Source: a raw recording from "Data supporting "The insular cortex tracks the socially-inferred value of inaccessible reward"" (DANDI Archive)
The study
Male mice learned that a cue predicts a chocolate milkshake, then got the cue with the reward out of reach while three, one or no other mice could get it. The authors ask how the anterior insular cortex represents a reward only others can reach, and whether social exclusion changes responses to physical pain.

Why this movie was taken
It is one of many recordings of the touch and pain test that followed each session, here after exclusion with three other mice having access; it was not chosen for what it shows. Awake wild-type C57BL/6J male Cage20-M1, intermediate rank. A head-mounted one-photon miniscope images GCaMP7f (brighter when neurons are active) through a GRIN lens. Left: fluorescence. Right: dF/F of the same field against each pixel's 25th percentile in this clip, -5.8% (black) to +52.3% (white). The 59.7 s clip starts 13.8 min into a 21 min recording; 200 frames, about 0.3 s apart, each averaging 3 raw frames. Pinprick logged at 14.8 s, perhaps approximate. No scale; orientation uncertain. Stored motion-corrected, 8-bit and apparently spatially filtered: dF/F is relative, and dark halos may be artefacts.

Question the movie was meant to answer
Does activity in the imaged field change around the pinprick, and if so where, when and in which direction?

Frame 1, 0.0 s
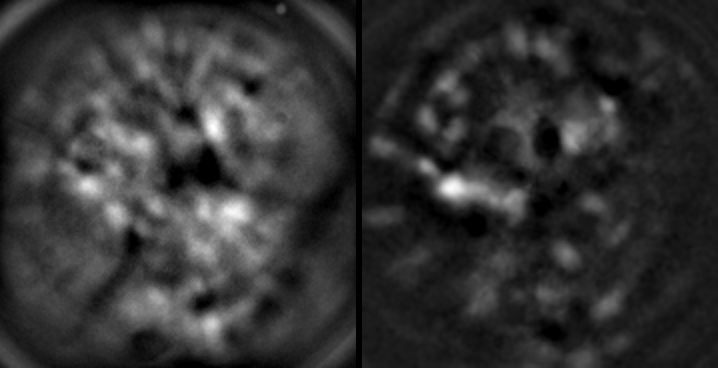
The anterior insular cortex of this awake mouse is already active before the pinprick, in a patchy way. Its neurons carry GCaMP7f, which brightens when calcium enters during spiking and, in other work, fades over a fraction of a second to seconds, so each bright patch reports recent firing by a cell or a few overlapping cells. In the fluorescence view, the dark branching gaps between labelled tissue are probably blood vessels.

The insula is known to combine bodily, painful and emotional signals. A pinprick excites skin nociceptors, whose messages reach it through spinal cord, brainstem and thalamus. The test, due about 15 s from now, asks whether that input recruits, suppresses or barely alters this population after the mouse was excluded from a reward three others could reach.

At this moment, one elongated group of neighbouring patches stands well above its own low-activity level, with one especially strong focus at its end. Weaker patches are scattered around the upper arc and elsewhere, while much of the field is near baseline. The elongated group could be several cells firing together, or blurred neuropil and out-of-focus cells. The pits beside it may be filtering halos, so they are not safe evidence of inhibition.

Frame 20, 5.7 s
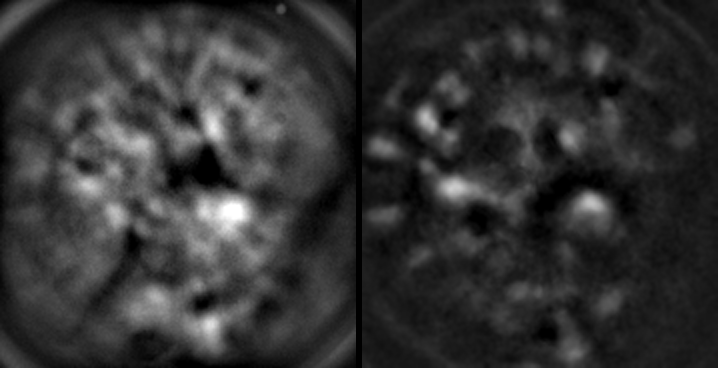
Activity in the insular population is shifting between local groups with no logged stimulus yet, so the pinprick will arrive on a moving baseline. Across the dark, probably vascular gap from the first active group, a second group builds up steadily from about 1 s to 5 s and has levelled off by now. GCaMP7f follows single bursts faster than this, so a climb of several seconds probably means sustained or rising firing, or neighbours joining in. Its broad, blurred outline fits several overlapping or out-of-focus cells better than one neuron.

Meanwhile the first group declines slowly; its tail fades most, while the strong focus stays active, suggesting that its members are not locked together. A few small patches near the edge also brighten late. Movement or anticipation could drive these changes, but behaviour is not visible here.

The dark rim deepens as the new group brightens, which supports a filtering halo, though it cannot exclude local suppression.

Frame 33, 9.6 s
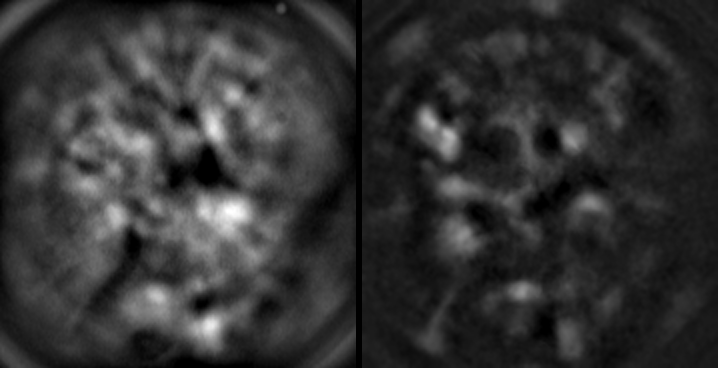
Before the pinprick, insular activity keeps passing from one local group to another, with no sign of the whole population rising together. The second group, which peaked near 5 s and was still high at 6 s, now sinks steadily, and the first group's strong focus also dims. Meanwhile tissue just beside that focus, almost quiet earlier, brightens from about 6 s and holds a broad plateau after about 8 s. In a neighbouring pair of patches, the weaker member catches up with its partner by about 8 s and both stay active, probably through sustained or repeated firing. A focus at the margin of the central, probably vascular gap, moderately active since the start, flares to about 30% dF/F at 6.6 s and then eases. A smaller patch lower in the field also strengthens, while spots at the near edge fade within about 2 s.

A thin line appears at about 8.4 s along the margin of a dark, probably vascular channel. It could be a process, but slight local tissue motion or a change in vessel width is more likely, so I would not count it as neuronal firing.

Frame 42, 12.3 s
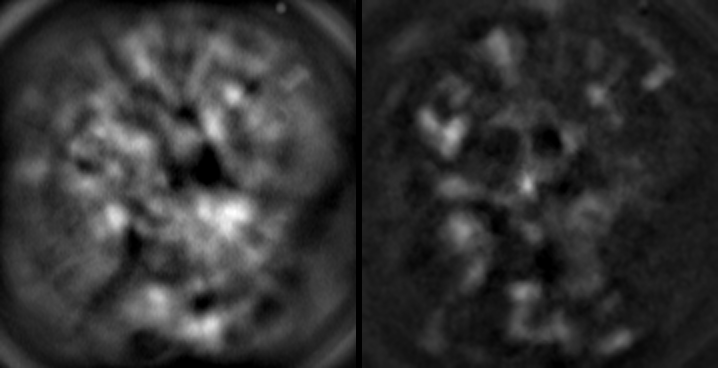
The insular population recruits several new sites about 2.5 s before the logged pinprick, while earlier ones fade, so activity becomes more dispersed without a field-wide rise. Near the centre, a small focus builds from about 10.2 s and stays bright after 11.4 s. The active patch lower in the field gains a neighbouring extension by 11.4 s that then spreads sideways, perhaps as adjacent cells join. By 12.0 s, patches also appear along the upper arc and near the outer edge; one edge patch is distinct in raw fluorescence too, and its abrupt onset fits a burst of firing.

The members of the upper pair part ways: the originally weaker one climbs to its peak near 10.8 s and then eases slightly, while its partner fades from about 10 s, which fits separate cells. The gap-margin focus sinks to its lowest level so far by 12.0 s, and the broad, arched patch across the field becomes dimmer and more diffuse.

An elongated patch beside the vascular channel rises between 10.8 and 11.4 s, then dims slightly. Fast rise and slower decay fit calcium, but vessel movement remains possible there. Handling or anticipation could contribute; because the log may be approximate, this is probably, not certainly, pre-stimulus activity.

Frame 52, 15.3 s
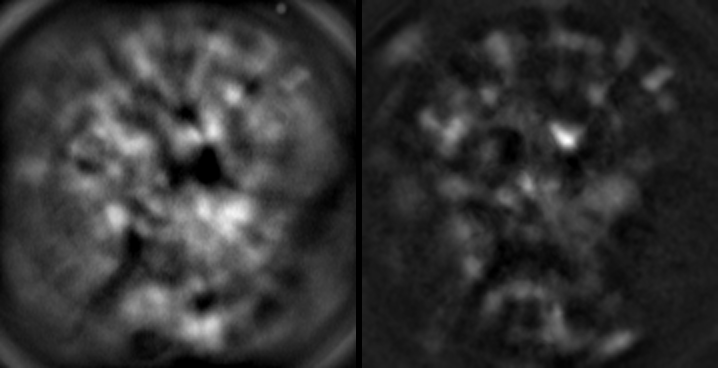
The insular population is still reorganising as the logged pinprick at 14.8 s passes, and half a second later there is no wave of recruitment across the field. The strongest change is at the margin of the large central, probably vascular gap. This site was active from the start and had sunk by 12.0 s; it now climbs again from about 12.6 to 12.9 s, in steps, and is the brightest site by 15.3 s at about 40% dF/F. Its brightest point lies slightly aside from before, so an overlapping neighbour may have joined. Because the climb began about 2 s before the log and the site had been active earlier, the pinprick cannot have started it unless the log is late, though the last step, from about 29 to 40% between 14.7 and 15.3 s, could include a sensory contribution.

A faint focus across the gap stirs from 14.1 s, again before the log. Around the earlier central focus, weaker neighbours appear by 14.4 to 14.7 s, while a broad patch across from it strengthens into 15.3 s. Faint signal also rises along the upper arc from 14.4 s. Meanwhile the once-strong pair dims and the lower group changes shape. Expectation, handling and early pain input cannot yet be separated.

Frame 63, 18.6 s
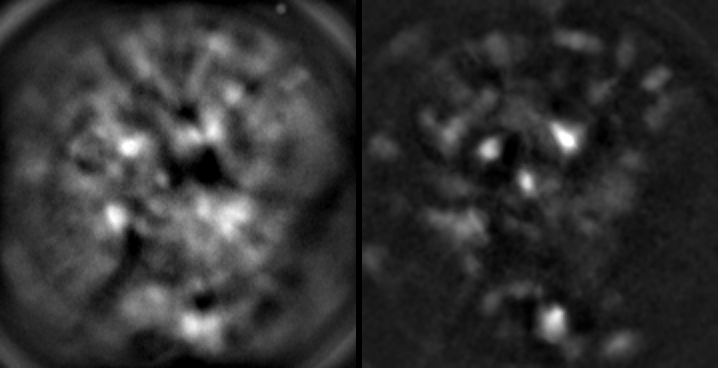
In the 0.5 to 4 s after the logged pinprick, several local insular foci strengthen, staggered rather than as one wave. The lower group's focus turns upward first, by about 15.3 to 15.6 s, and climbs from about 11 to 41% dF/F by 17.4 s; the central focus follows within about half a second and peaks near 18.0 s. The vessel-margin focus, already high, climbs on to about 48% at 18.0 to 18.6 s and stays the strongest. A broader patch near the branching vessel strengthens between 16.2 and 17.1 s, then extends sideways, probably as neighbouring cells or neuropil join in. The compact focus across the central gap, which had stirred weakly around the log, rises steeply from about 17.1 s and is still bright and rising at 18.6 s, in raw fluorescence too. The pit beside it was already deep by 15.3 s, so it is not simply a halo of this rise.

In human recordings, insular potentials to a painful skin stimulus peak within about 0.3 s but also follow touch, sound and sight (PMC4703221). The first two rises begin within about 1 s of an approximate log, so early input could contribute to them; the later ones suggest later processing, arousal or withdrawal movement. Ongoing turnover remains an alternative for all.

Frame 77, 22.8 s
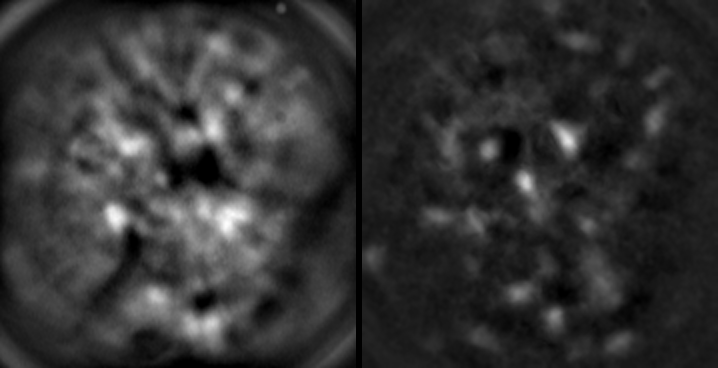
Between 4 and 8 s after the logged pinprick, most of the strong insular foci wane at different rates as weaker sites take over. The lower focus and the compact focus across the central gap decline steadily from about 19.2 s, over several seconds. That is slow for GCaMP7f decay after one burst, so firing is probably tapering. The vessel-margin site loses about a quarter of its signal yet remains strongest. The central focus sags until about 22.2 s, then rebrightens with a tail by 22.8 s, suggesting renewed firing and perhaps a recruited neighbour. Beside the branching vessel, the lateral part peaks near 20.1 s and fades.

Near the lower group, a patch consolidates from 20.7 s; a diffuse one appears across from it by 22.2 to 22.8 s, more like neuropil or out-of-focus cells. Such continued turnover resembles the pre-prick pattern.

The pit beside the compact focus stays deep as that focus loses about a third of its signal, which a simple halo would not do; vessel change or low local activity may contribute.

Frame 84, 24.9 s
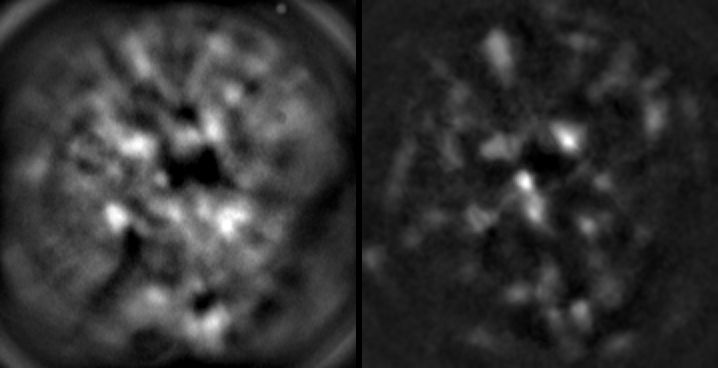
The insular population goes on swapping active sites 8 to 10 s after the logged pinprick, still without a field-wide rise. An elongated patch between the radiating, probably vascular channels near the upper arc brightens again from about 23.4 s, grows until about 24.3 s and then holds. The same place was active before the prick, from about 12 s, so this is a return, also visible in raw fluorescence, that fits renewed firing by one or several overlapping cells. The central focus stays strong while its tail becomes a distinct second focus, supporting a recruited neighbour. In the lower field, a small patch emerges from 23.4 s as the diffuse one across from it fades.

The pit beside the compact focus fills in by 24.0 s although that focus persists, then brightens above baseline in dF/F and raw fluorescence, making the compact patch extend toward the gap. Another cell group probably starts to fire where the pit was, so the pit may have marked its quiet state. Darkness then deepens within the central gap, which looks wider in raw fluorescence, and thin lines appear along its margins. Vessel dilation, local tissue movement or a halo of the new signal is possible, so the vessel-margin site's late brightening is less certain as firing.

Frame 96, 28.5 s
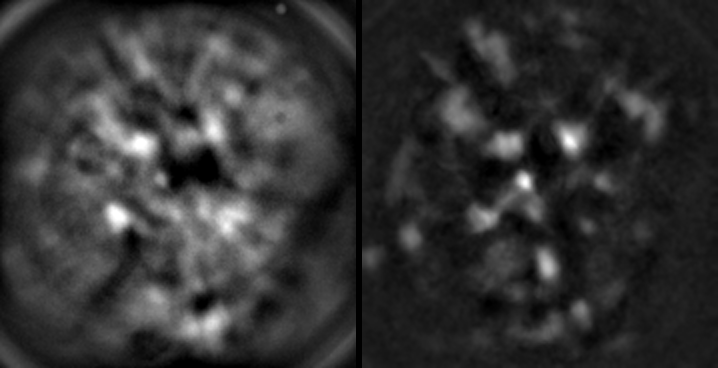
The insular population keeps replacing its active sites 10 to 14 s after the logged pinprick, and a late burst of recruitment makes activity more dispersed. Below the central focus, a new patch emerges by 26.7 s and is strongest at 28.5 s after a brief dip. Between 27.9 and 28.5 s, several separated sites rise nearly together: a broad patch toward the upper arc that had been building since about 25.5 s, a compact outer patch, and an elongated group across the field. Shared input or arousal could link them, but thin streaks along the radiating channels suggest slight local movement too.

The central focus stays bright while its recently recruited neighbour fades, and a band forms on its other side by 26.1 s, reaching a patch that later strengthens. Overlapping cells or neuropil are likelier than spread along one process.

Beside the central gap, the compact focus hands over to the source that appeared in its neighbouring pit: the first falls by nearly half while the second gains strength and becomes the brighter of the two. Opposite trends this close together point to separate cells, and a change in the vessel alone explains them poorly. This delayed turnover still offers no clear pain signature.

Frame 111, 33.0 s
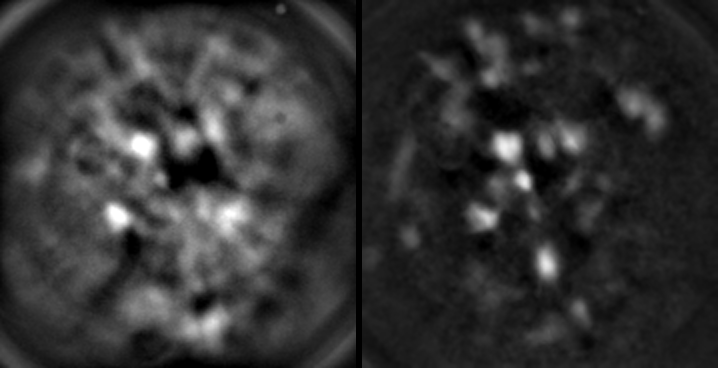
The insular population continues its local turnover 14 to 18 s after the logged pinprick, and sites that rose together near 28.5 s now part ways: the compact outer and broad upper patches fade while the elongated group across the field persists. That weakens the idea of one sustained shared drive.

The strongest change is at the central gap. Its recently recruited flanking focus climbs to a peak around 30.6 s, then eases only slightly, as expected if firing continues. It exceeds the top of both the raw and dF/F scales at its peak, so the true maximum is hidden. Its opposite neighbour dims by 30.6 s and then steadies. Between them, a formerly dark strip brightens from about 31.5 s, probably another cell group or neuropil, though vessel change remains possible. A dark area deepening beside the surging focus may be a halo, vessel change or reduced activity.

The band linking the central focus to its neighbouring patch fades while both ends stay active, and the patch strengthens by 32.4 s, favouring separate sources. So late, none of this is specifically attributable to pain.

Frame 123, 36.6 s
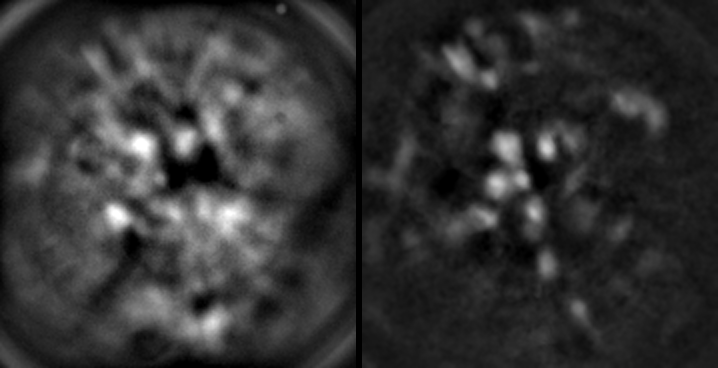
Activity in the insular population moves among closely spaced sites 18 to 22 s after the logged pinprick, again without a field-wide rise. The clearest recruitment is beside the small bright focus at the gap margin: a faint neighbour, just detectable at 33.0 s, climbs to about 34.8 s and then holds, while that focus dims. A second site just beyond them, the neighbour first recruited near 22.8 s, rebuilds from 34.8 s to 36.6 s. These opposite trends suggest different cells taking over, and the return shows that a site can drop out and be recruited again.

The strip between the two gap-flanking foci sharpens into a compact focus by 34.2 to 34.8 s and brightens in raw fluorescence, favouring a cell group over vessel change alone. The flanking foci weaken meanwhile, and the strong focus farther down the field fades slowly.

By 36.0 s an elongated patch rises between the radiating channels, also in raw fluorescence; firing is likely, though slight local movement could contribute. A round pit deepens exactly where the first group's strong focus stood at the start, so lost activity is its likeliest cause; darkness within the gap may be halo or vessel change. This late turnover gives no specific sign of pain.

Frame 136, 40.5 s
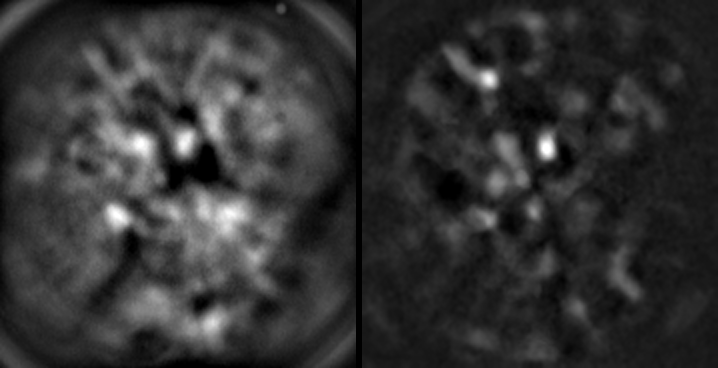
The insular population narrows its strongest activity to a few sites 22 to 26 s after the logged pinprick, as much of the central cluster quiets. A compact focus bordering the central gap brightens by 37.2 to 37.8 s, eases slightly, then is strongest at 40.5 s, which fits sustained firing with a renewed burst. Its diffuse neighbour fades by about 38.4 s, and the cluster across the gap declines slowly, so these nearby sources are not locked together.

In the elongated patch between the radiating channels, the inner end intensifies from 37.2 s while the rest thins and dims. Separate cells in one blurred patch would explain this better than tissue movement alone.

Far down the field, a new patch builds from about 37.8 s and extends by 39.9 to 40.5 s, also in raw fluorescence, probably as neighbouring cells join. Darkness within the gap eases, then a pit forms on the compact focus's other side; halo, vessel change or reduced activity remain possible. This is continued turnover, without a specific pain signature.

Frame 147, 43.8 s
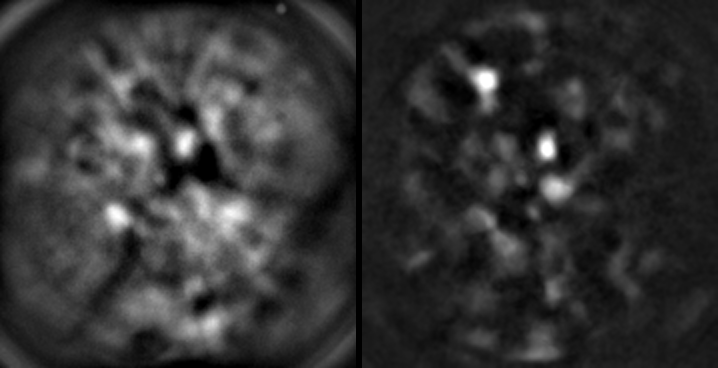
The insular population recruits a new site beside the central gap 26 to 29 s after the logged pinprick, while the compact focus bordering that gap stays strongly active. A diffuse patch at the gap's lower margin appears by 41.1 s, grows slowly until about 42.6 s, then brightens faster into 43.8 s. This gradual build fits sustained or rising firing, perhaps with neighbouring cells joining. A vessel-related change is possible at this margin, but the neighbouring focus stays steady, which argues against a shared shift.

In the elongated patch between the radiating channels, the inner end surges after 42.6 s, also in raw fluorescence, as its outer stretch dims further; this strengthens the case for separate cells. Between the central cluster and the lower field, a mid-field group begins to emerge by about 41.7 s and persists, while the central cluster and the patch far down the field fade.

A round dark pit beyond the central cluster fills in between about 43 and 43.8 s without a strong adjacent focus fading, so a halo explains it poorly. It sits where the first group's strong focus was at the start of the clip, so activity there is probably recovering from a silent period. The staggered timing remains local turnover, not an identifiable pain response.

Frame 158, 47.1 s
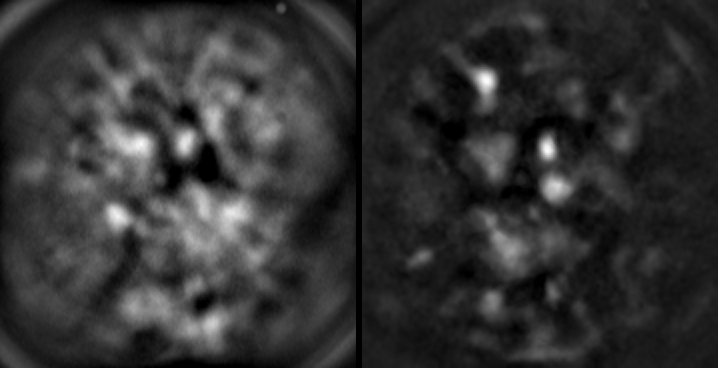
The insular population adds broader, weaker activity around a few intense foci 29 to 32 s after the logged pinprick. The compact gap focus and the inner end of the elongated patch dim gradually but remain the strongest sites, as expected if sustained firing is tapering, while the gap's lower-margin patch stays active and eases only late.

Meanwhile the central cluster, which had been fading, reawakens: its separate weak patches merge into one broad patch by 45.9 s that strengthens into 47.1 s. The mid-field group beyond it broadens from about 45.0 s, and diffuse signal joins beside it by 46.5 s. These soft outlines fit neuropil or several overlapping, out-of-focus cells. A small elongated patch toward the outer edge brightens at 45.9 to 46.5 s, then drops by 47.1 s, more like a brief burst.

Dark bands deepen around the broad patch, the deepest over the pair of patches that was strong near 11 s, so lost activity there is at least as likely as a halo. A thin line appears near the lens edge by 47.1 s, so slight local movement may contribute. The timing still does not identify a pain response.

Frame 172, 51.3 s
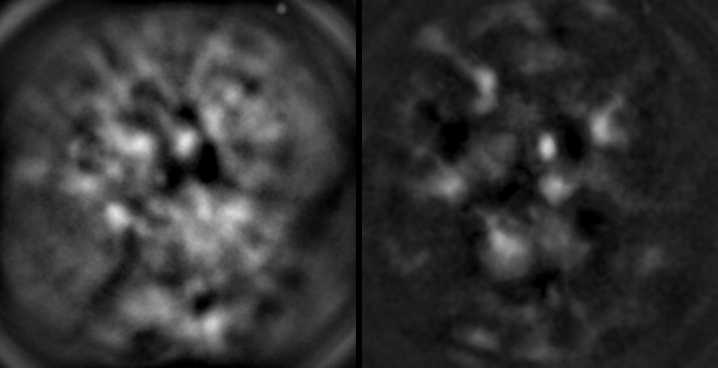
The insular population hands activity to other sites 32 to 36.5 s after the logged pinprick, while most of its strongest foci wane. The gap focus, its lower-margin neighbour and the inner end of the elongated patch dim slowly, and the broad central patch fades.

Across the gap, a faint loop with a streak appears by 48.6 s and becomes a compact patch by 50.7 s. Rising firing is likely, though the streak leaves room for slight local movement. On the opposite side of the broad patch, a site emerges by 50.7 s and strengthens into 51.3 s, also in raw fluorescence. It overlaps the first group's strong focus, which had fallen below its baseline by about 34 to 43 s, so the same cells or close neighbours are probably active again. The mid-field group peaks around 49.2 to 49.8 s, then eases. The elongated patch's outer stretch brightens last as its inner end declines, again suggesting separate sources.

The deepest pits now lie on the vessel-margin site, the once-strong pair and the edge of the second group, all active earlier; about nine-tenths of the pit area had been active before, against about a third of the field. They mainly mark sites now quiet, though halo and vessel change remain possible. These staggered changes still give no identifiable pain response.

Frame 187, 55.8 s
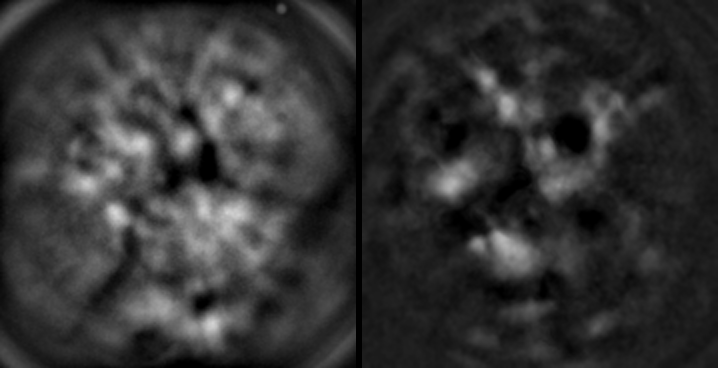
The insular population again redistributes its activity 36.5 to 41 s after the logged pinprick, with neighbouring sites rising as the compact gap focus tapers. The returning site at the first group's old focus surges first, peaks around 52.8 to 53.4 s at nearly its opening strength, and eases slowly, as sustained firing would. Across the gap, the patch lengthens into a band by 52.8 to 54.3 s; its outer part also brightens in raw fluorescence, suggesting more cells join. The mid-field group dips until about 53.4 s, then recovers beside a new small focus, probably a separate source.

In the elongated patch, the old inner end fades until about 53.4 s and beads then replace it by 55.8 s, nearer the centre. The gap's lower-margin patch spreads toward the band at the same time, but streaks along the channels leave slight local movement possible.

The pit between gap focus and band fluctuates, then becomes large and round although that focus dims. It covers the vessel-margin site that was strongest around the prick and is now at the bottom of the dF/F scale, so silence of those cells is a likely cause; surrounding activity could still add a halo, and a vessel change is possible. Nothing here is identifiably pain-evoked.

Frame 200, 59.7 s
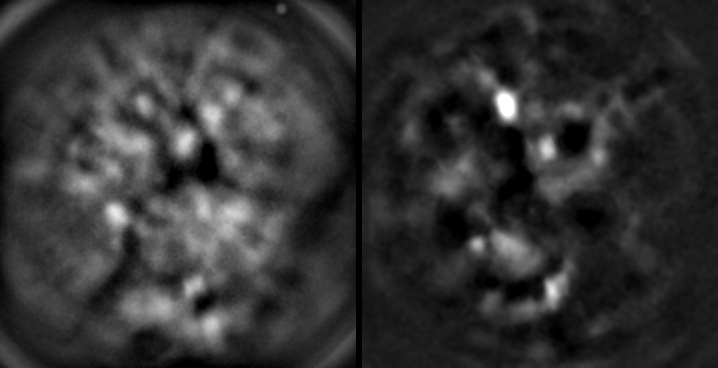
The insular population ends the clip still recruiting local sites, 41 to 45 s after the logged pinprick. The inner bead between the radiating channels surges to 58.5 s, also in raw fluorescence, while its outer partner fades after 57.0 s. This again suggests separate cells, with the inner one firing strongly. It reaches the top of the dF/F scale from about 57.3 s, so its apparent plateau may hide further change.

Beyond the mid-field group, a patch emerges by 57.0 s and climbs to the end. It is compact in raw fluorescence, favouring firing, although its curved extension borders a dark, probably vascular spot. The gap focus rebrightens at 59.1 to 59.7 s, suggesting renewed firing, while the returned first-group site wanes. The pit beside the gap focus shrinks in the last second, opposite to a simple halo.

Overall, activity changes around the prick, but comparable turnover precedes and outlasts it: the difference between the 2.7 s before and after the log is ordinary for this clip. The spatially filtered field mean barely varies, so a uniform rise or fall may have been removed and cannot be judged. A shared rise in even a small part of the field should have stood out, but one trial cannot exclude a small local pain response.

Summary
Neurons in the anterior insular cortex carry GCaMP7f, which brightens when spiking lets calcium in. Throughout the minute, activity passes among local sites, probably single cells or overlapping neighbours with neuropil. Before the prick, an elongated group with a strong focus is active at 0 s; a second group across a probably vascular gap peaks near 5 s, and new sites join by 12.3 s. A vessel-margin focus, active early and low by 12.0 s, climbs again from about 12.6 s, before the logged prick at 14.8 s, and peaks near 18.0 to 18.6 s. Lower, central and gap-flanking foci strengthen between 15.3 and 18.6 s, mostly waning at different rates by 22.8 s. Dispersed recruitment follows near 28.5 s, a very strong gap-flanking focus near 30.6 s, intense foci from about 40.5 to 43.8 s joined by broader weak activity at 47.1 s, a return of activity at the opening focus by 53 s, and a saturating inner bead by 58.5 s. Many sites rise over seconds and hold, which fits sustained or repeated firing. The insula is known to combine bodily, painful and emotional signals, but behaviour is unseen here.

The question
The movie answers this partly. Activity changes around the pinprick, locally and in both directions, but not unusually: the difference between the 2.7 s before and after the log is in the middle of the range for this clip, whereas a simulated 15% rise in one twentieth of the field would stand out. The strongest site began climbing about 2 s before the log and had been active earlier. The best candidates for a response are the lower focus, which rises from about 11 to 41% dF/F between 15.3 and 17.4 s, and the central focus just after it; the branching-vessel patch and the compact gap focus follow later, and the compact focus had stirred before the log. The once-strong pair keeps fading, as it did before the prick. Similar turnover occurs before the prick and long after it. A uniform field-wide change cannot be judged, because spatial filtering leaves the field mean nearly constant; unfiltered one-photon recordings carry large background fluctuations (PMC5871355). One trial, approximate timing and relative dF/F cannot separate pain from expectation, movement or ongoing activity, nor exclude a small response. Even a time-locked response would need touch controls, since human insular potentials also follow touch, sound and sight (PMC4703221).

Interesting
1. Nearby sites take turns, often holding activity for seconds (5.7 to 9.6 s, 33.6 to 36.6 s), and some return: the opening focus falls below its baseline by about 34 to 43 s and is active again near 53 s. This could reflect recurring or competing ensembles or changing internal state. The turnover is fairly certain, its cause unknown, and overlapping neighbours could mimic a return. Longer recordings with cell extraction, behaviour video and shuffled-timing controls would test whether sequences recur.

2. The elongated patch between radiating channels behaves as separate sources: its inner end surges by 43.8 s as its outer stretch dims, and a different inner bead dominates at 59.7 s. Adjacent cells with different inputs are likely, with moderate confidence. Two-photon imaging could resolve them.

3. Most deep dark pits lie on sites active at another time: one fills by 24.0 s and becomes the very strong focus of 30.6 s, and late pits cover the opening focus, the once-strong pair and the vessel-margin site. They probably mark quiet periods of those cells rather than only filtering halos, with moderate confidence; vessel change and filtering remain possible contributors. Unfiltered data with a calcium-independent reference channel and a vessel dye would help separate these.

